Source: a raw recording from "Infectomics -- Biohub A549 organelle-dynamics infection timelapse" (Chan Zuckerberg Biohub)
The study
Live A549 human lung adenocarcinoma cells carrying fluorescent reporters were imaged in 3D over time on Mantis, a combined label-free and light-sheet microscope, under three conditions: uninfected (well B2), dengue virus at MOI 5 (B3) and Zika virus at MOI 5 (B4), with 81 fields each.

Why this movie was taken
It is one field of the Zika well, part of a systematic collection for comparing cell and organelle dynamics between conditions; it was not chosen for what it shows and may be uneventful. Left panel: fluorescence, green = CAAX-mScarlet (plasma membrane), magenta = H2B-IFP (nucleus). Right panel: label-free phase of the same field, one plane. There are 11 frames, 120 min apart, from 5 to 25 h after infection (taking the archive's 'hours post perturbation' as the first frame); 0.260 µm per pixel. No channel reports which cells are infected. The fluorescence is a projection that may not span the cells' whole depth, shown with gamma 0.7 and fixed contrast; the brightest parts can saturate. Bleaching, drift and focus are uncorrected. Fields of one well can overlap, so they are not independent replicates.

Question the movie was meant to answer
Do cell shape, plasma membrane, nuclei and cell number change between 5 and 25 h after Zika virus was added, and if so how, when and in which cells?

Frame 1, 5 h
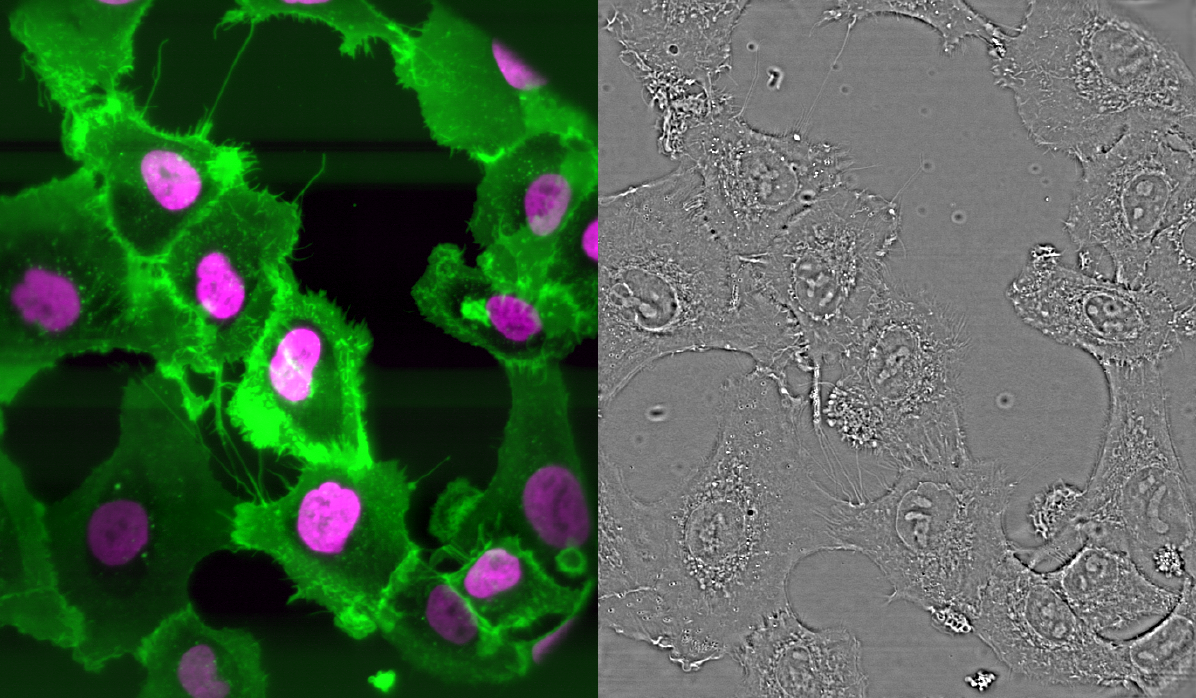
These are A549 lung adenocarcinoma cells, flat and adherent, which normally spread, crawl and divide as a loose epithelial sheet. CAAX-mScarlet is lipid-anchored to the inner face of the plasma membrane and outlines cell edges and protrusions; H2B-IFP marks chromatin. In other work, Zika enters such cells by endocytosis, replicates on remodelled ER and usually begins releasing new virus later in the first day. The movie therefore asks whether that cytoplasmic programme eventually alters cell shape, membrane, nuclei or survival. At MOI 5 most cells probably met virus, but neither reporter shows which are infected.

At 5 h the cells look largely healthy. About 17 nuclei, some cut by the field edge, all appear to be in interphase, with smooth chromatin and nucleoli visible as H2B-poor holes and as dense bodies in phase. Cells form connected chains around open gaps, holding broad adhesions, short filopodia and surface ruffles. Long thin membrane strands, probably retraction fibres or intercellular bridges, suggest recent movement. Membrane label differs greatly between cells, probably through reporter expression and membrane folding. A few granular clumps lie among the cells; one beside the most strongly labelled central cell coincides with intense CAAX and could be blebbed membrane or dead-cell remains. Such material is already present this early, so it cannot be attributed to Zika.

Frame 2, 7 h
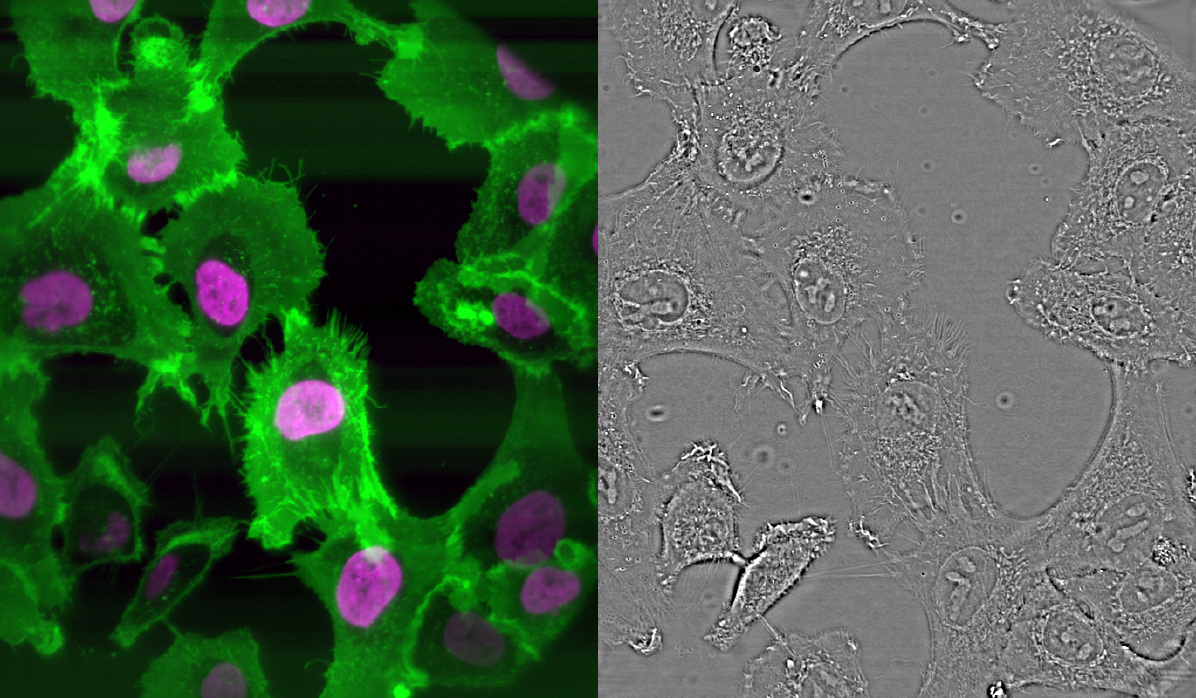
The large, flat, weakly labelled cell at lower left has almost certainly divided. Two compact cells now occupy its territory, joined at a narrow contact, with small, faint H2B nuclei and the parent's low CAAX level. Rounding, chromosome segregation and cleavage fell between frames, so mitosis is inferred. The daughters' strong phase contrast suggests they are still thick and only beginning to respread. At least this cell could complete division in the Zika well, though its infection status is unknown.

The strongly labelled central cell has lengthened toward its lower neighbour, and its nucleus has shifted the same way and lost its indented outline. Parallel spikes at its opposite edge are probably retraction fibres, left as adhesions hold while the cell body moves. Its intense CAAX patch and the overlapping granular clump are gone, which favours transient folded membrane or displaced debris over lasting damage. Gaps have opened between the cells above it, now bridged by membrane strands. No collapsed or fragmented nuclei are visible.

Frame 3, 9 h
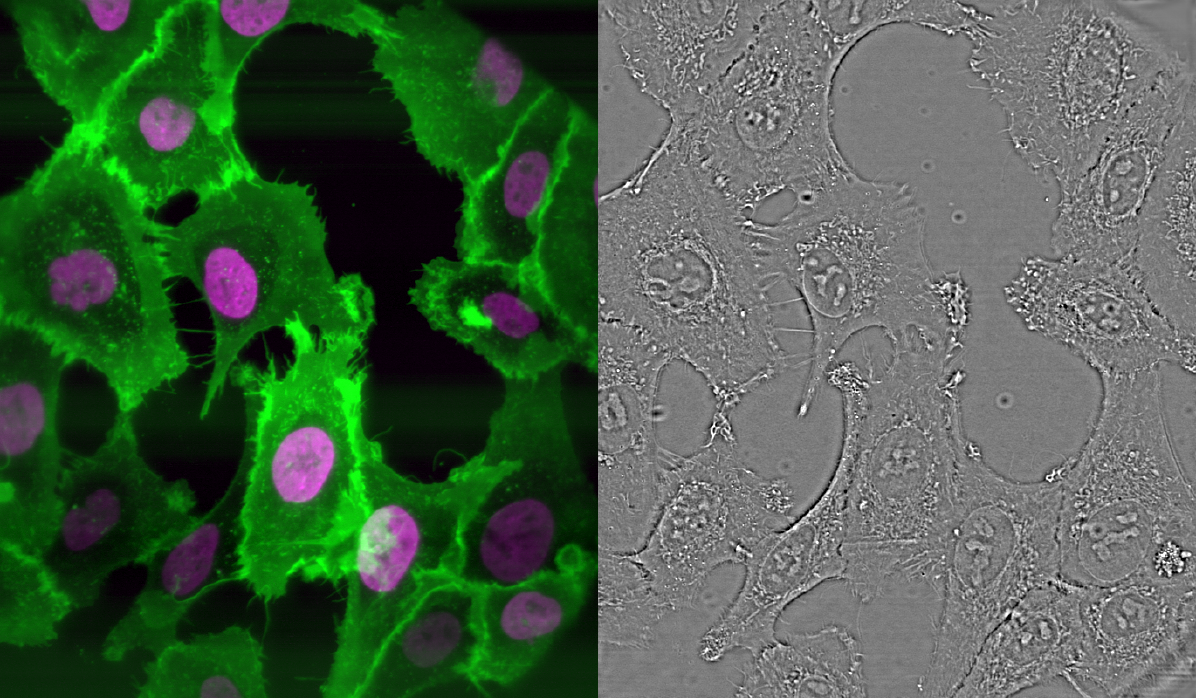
The two daughters have come out of division and rebuilt an interphase shape. Both have flattened and spread, their H2B nuclei are larger, and nucleoli are clear in phase, as expected when chromatin decondenses and adhesions re-form. This strengthens the inferred mitosis. One daughter now sends a long, thin sheet up alongside the central cell, ending in a ruffled tip.

The central cell has kept shifting toward its lower neighbour and now overlaps it: strong CAAX covers about half of that neighbour's nucleus, where only its edge was covered at 7 h. The projection cannot show which cell lies on top. The cell above has drawn its lower margin into a tapered tail, with taut strands to its left-hand neighbour, while its opposite side ruffles, consistent with ongoing migration.

The round granular body near the top has gone, probably detached or taken up. No nucleus is collapsing, and nothing here is distinguishable from ordinary A549 crawling and respreading.

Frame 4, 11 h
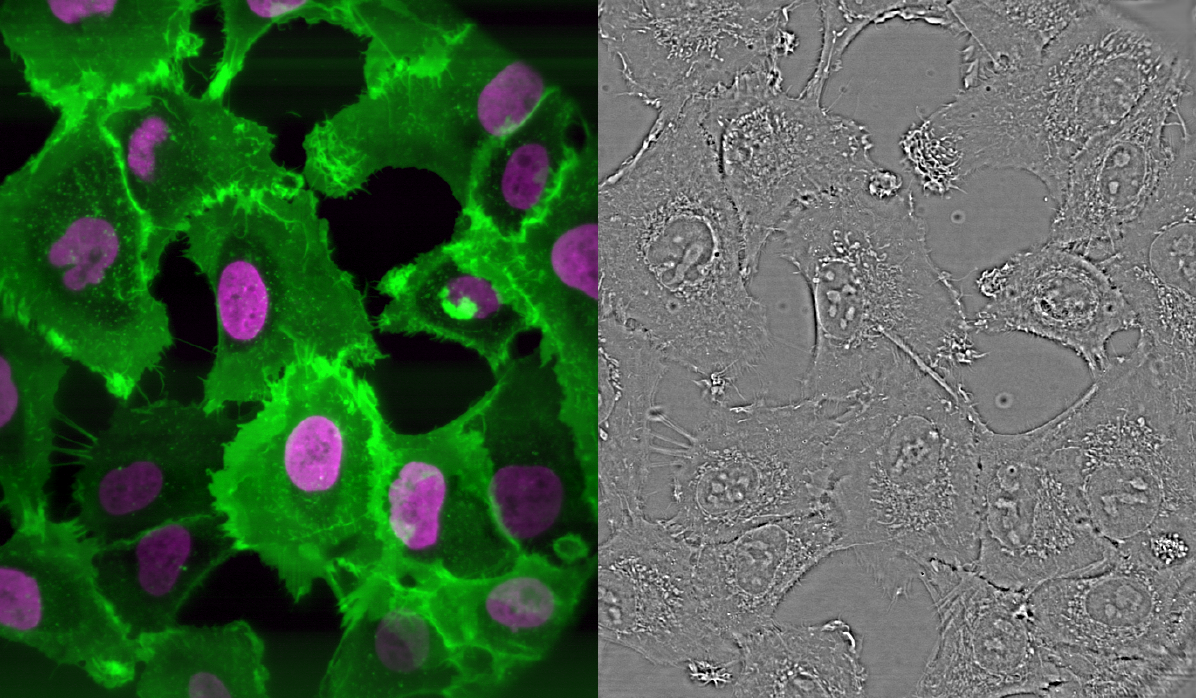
The cells are remodelling their edges and closing some of the gaps between them. The cell above the central cell has replaced its tapered tail with a broad sheet, so the tail was probably a reversible protrusion or a partial retraction rather than the rear of steady migration. The neighbours above it have extended toward each other across the upper gap. Their tips nearly meet, one carrying a dense crown of CAAX-rich ruffles, the kind of folding Rac-driven actin produces. The central cell has widened toward the daughters, and the long sheet one of them held at 9 h is gone.

One upper nucleus has become indented, probably through crawling strain, since its chromatin stays uncondensed. In the small cell on the right, a bright CAAX patch beside the nucleus has enlarged and now overlaps it. This could be endomembrane or folded surface; Zika-remodelled ER is only one untested possibility.

Nuclei entering or leaving at the edges explain changes in count; no new division or death is visible.

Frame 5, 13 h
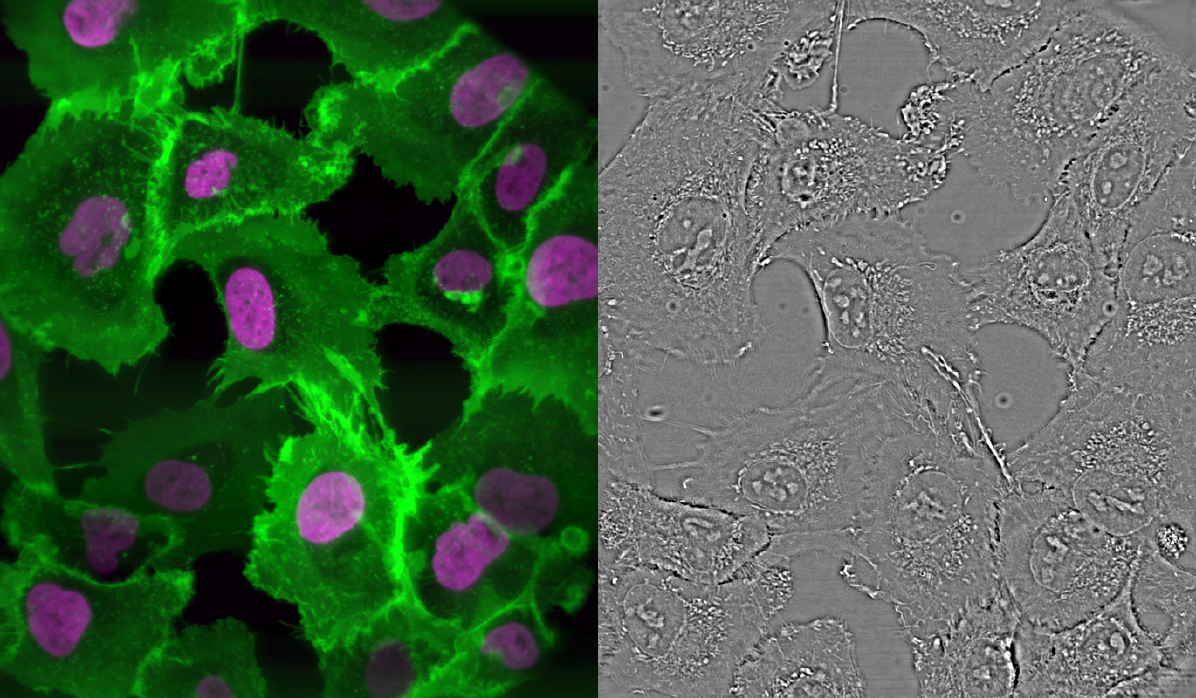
The strongly labelled central cell is now pulling away from the cell above it. Its body and nucleus have shifted further from that neighbour, and its formerly broad upper margin has become a bundle of streaked, CAAX-rich membrane reaching back to it. These are probably stretched folds and retraction fibres, held by adhesions that release more slowly than the cell body moves. Its lower right neighbour has moved the same way. Strong CAAX no longer covers half of that neighbour's nucleus, which has turned, become lobed and now abuts the next one, probably through crowding.

The indented upper nucleus has largely rounded out but keeps a small notch on the same side, so the strain is mostly, not fully, reversed. In the small cell on the right, the CAAX patch has compacted into a crescent beside the nucleus, which favours a juxtanuclear compartment such as Golgi or recycling endosomes, though folded surface remains possible. The two daughters have probably slid past each other in opposite directions, leaving their nuclei only slightly farther apart (about 23 µm, from 20).

No new division, chromatin collapse or cell loss is visible; nothing here singles out infection.

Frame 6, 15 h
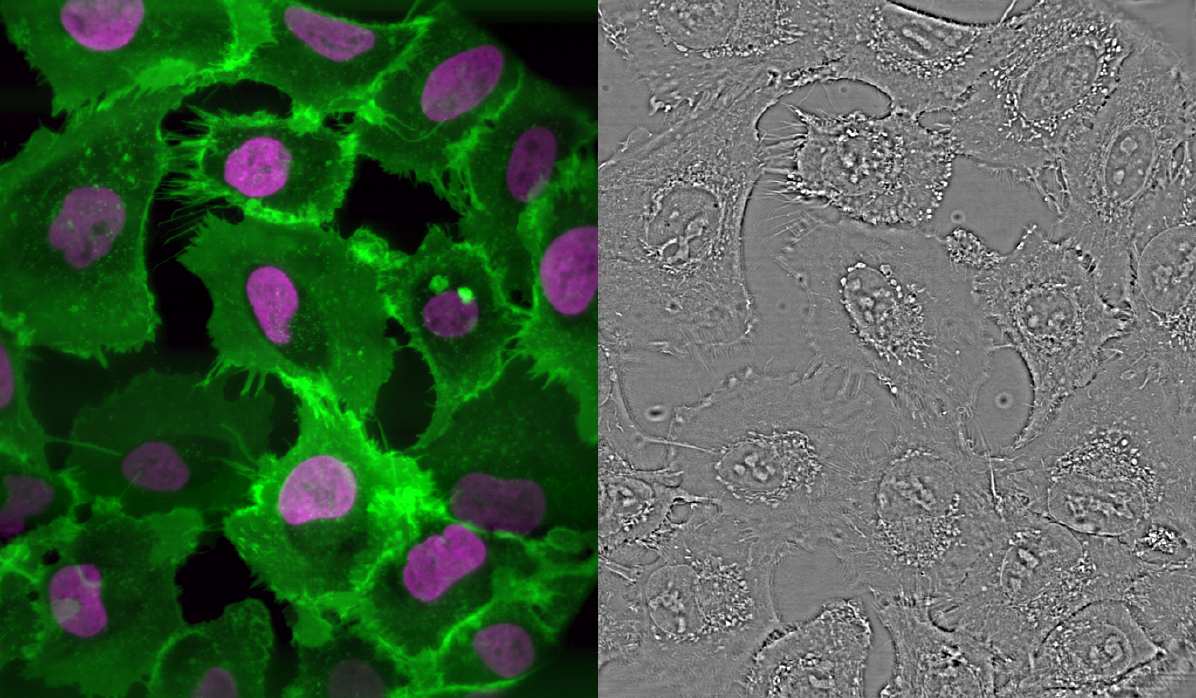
The upper cell whose ruffled tip reached across the gap has contracted and pulled away from its large left-hand neighbour. A fringe of parallel CAAX-positive retraction fibres now spans the space they shared, while the ruffled extension on its opposite side has withdrawn. Losing both ends suggests contraction as well as movement. Its strong phase contrast indicates a thicker body, and its nucleus is larger and rounder. Approaching mitosis is one possibility, but the chromatin is uncondensed.

In the small cell on the right, the nucleus has slid past the CAAX crescent, which now appears as two compact bodies on its opposite side. This further favours an internal compartment over folded surface; Golgi, endosomes or Zika-altered membrane remain untested. The lower-left nucleus has become shallowly concave where it faces a round cytoplasmic zone rimmed with phase-dense granules. In other A549 work, Zika replication vesicles gather on one side of the nucleus [PMC13288479], but ordinary perinuclear organelles could sit there too.

The central cell has shifted slightly back upward, so its pull-away was not sustained. No division or death is visible.

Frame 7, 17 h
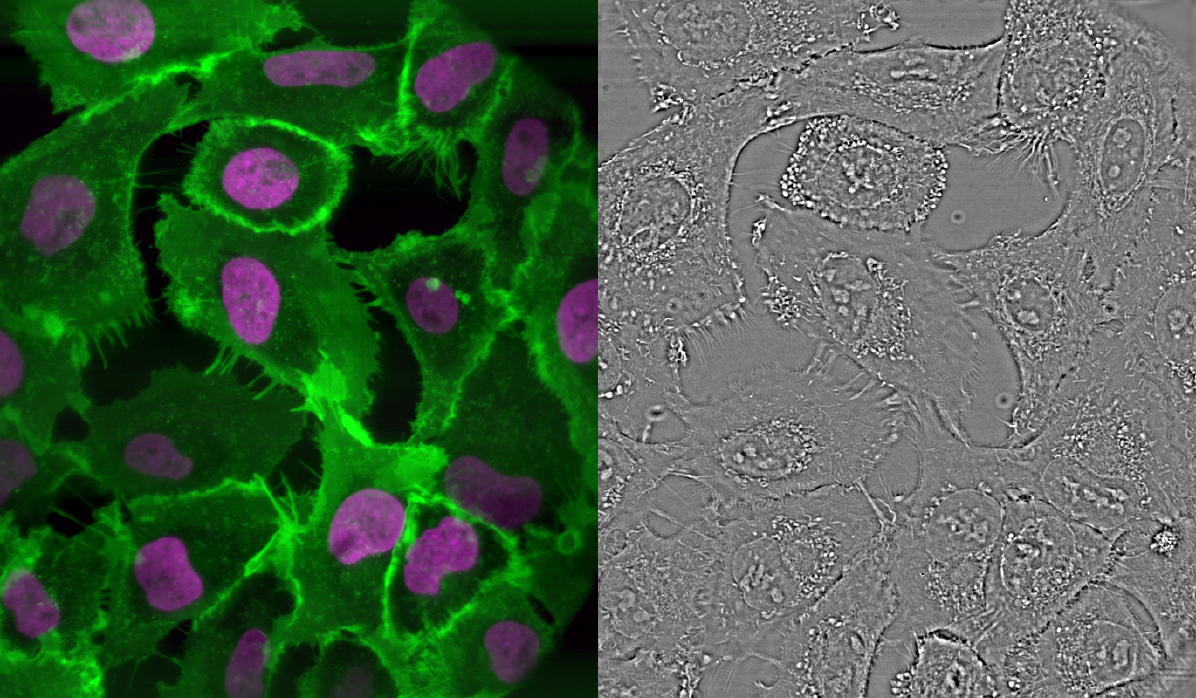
The strongly labelled central cell has resumed its retreat from the cell above it, so the pause at 15 h was temporary. Its nucleus has moved away again, and the streaked membrane reaching back has condensed into a thick CAAX-rich tether. Most of its bright ruffles are gone and its surface is more even, probably because folded membrane flattened as the cell spread. It now meets its lower right neighbour, whose nucleus is more deeply lobed, along a sharp CAAX-rich border.

The contracted upper cell has lost its retraction fibres and become compact and smooth-edged. Its large nucleus and strong phase contrast keep mitotic entry possible, but nucleoli persist and chromatin has not condensed.

At lower left, the cell with the concave nucleus has probably crawled about 24 µm into the adjacent gap. The concavity has not relaxed: it still faces the same round, granule-rimmed zone, which travelled with the nucleus. That favours a perinuclear compartment pressing on it over a passing squeeze. The right-hand cell's two CAAX bodies have shrunk to one small spot, arguing against a steadily growing compartment. No division or death is visible.

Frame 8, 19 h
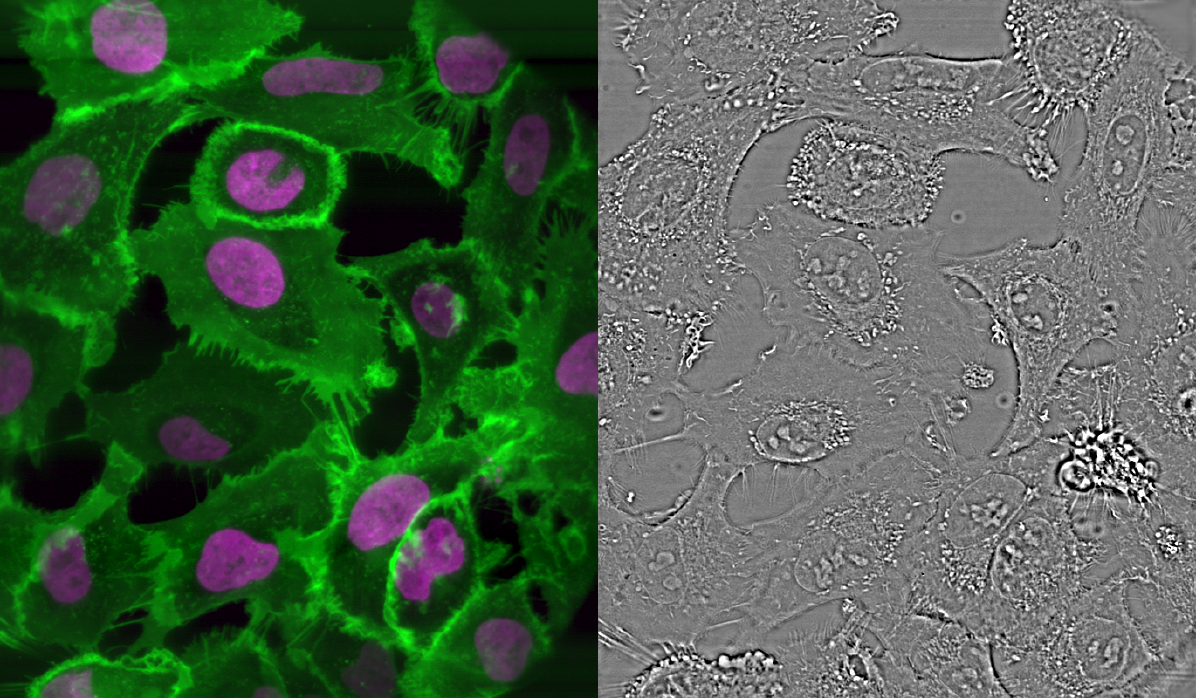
A cell has probably died, the first clear candidate in this movie. At 17 h the weakly labelled cell beside the lobed-nucleus cell was flat, with an intact nucleus. Now that nucleus is gone, leaving a few small H2B specks beneath a blebbed, highly refractile mass with radiating fibres. Such rapid contraction and nuclear fragmentation fits apoptosis better than mitotic rounding, which should leave compact chromosomes, although the projection may miss chromatin lifted above its depth. Gaps have opened around the remains, while neighbouring membrane is heavily ruffled. Zika-triggered death is plausible, but sporadic death or light damage could look the same.

The central cell's thick tether to the cell above has thinned to several strands, so they have nearly separated. The compact upper cell's nucleus has gained a deep notch but has not condensed, weakening the case for imminent mitosis. In the small right-hand cell, a CAAX crescent has returned beside the nucleus, supporting a dynamic compartment rather than progressive loss or growth.

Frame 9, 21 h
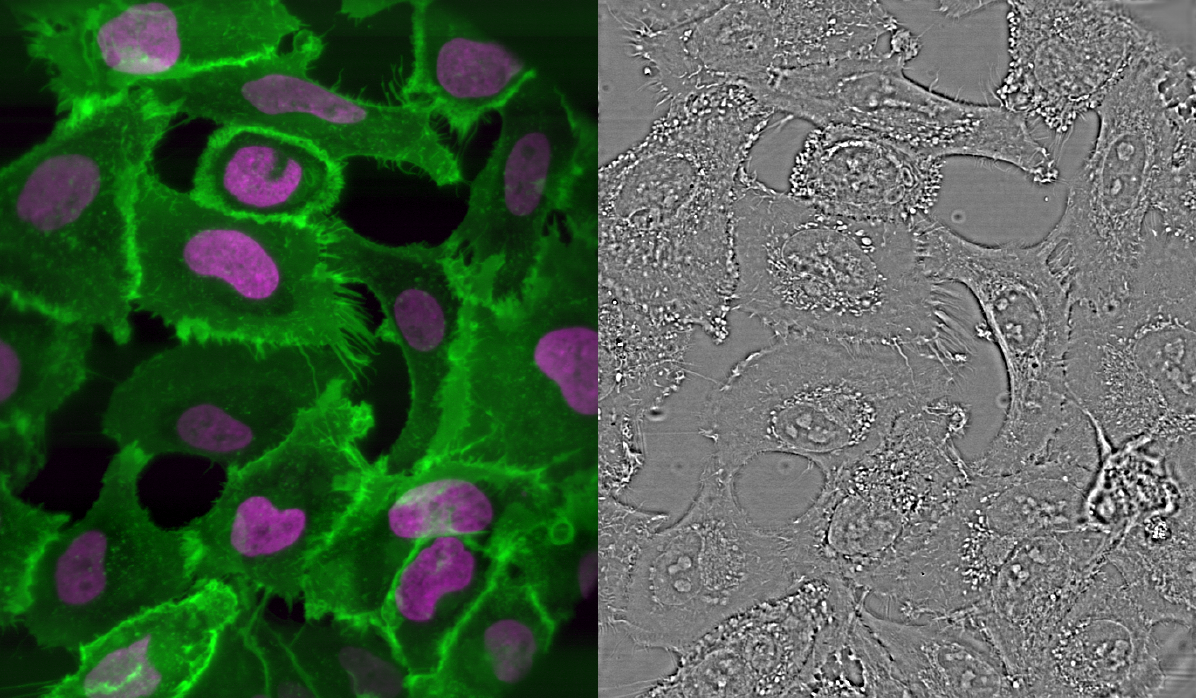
The neighbours are sealing the sheet around the dead cell. Most gaps that surrounded it at 19 h are filled by spread membrane, and the large cell at the right edge has brought its nucleus inward and laid a broad CAAX-positive sheet against the small cell. The refractile mass persists with taut fibres, but its H2B specks have almost vanished, consistent with chromatin breakdown, uptake or lifting out of the projected depth. This supports death over mitosis; no daughters appeared. Its link to Zika remains untested.

The tether between the central cell and the cell above has given way. The upper cell's tail has retracted, leaving a fan of retraction fibres, while the cell to the central cell's left, probably the one that crawled in from the lower left, pushes a ruffled tip into the vacated space. Its nucleus is notched toward its cluster of dense granules. The central cell's nucleus has moved toward the remains and turned sideways; its neighbour's nucleus has smoothed its small lobes but remains concave.

The small cell's CAAX crescent has gone again, confirming it is transient. The compact cell's nucleus is more deeply notched but uncondensed. No second death is visible.

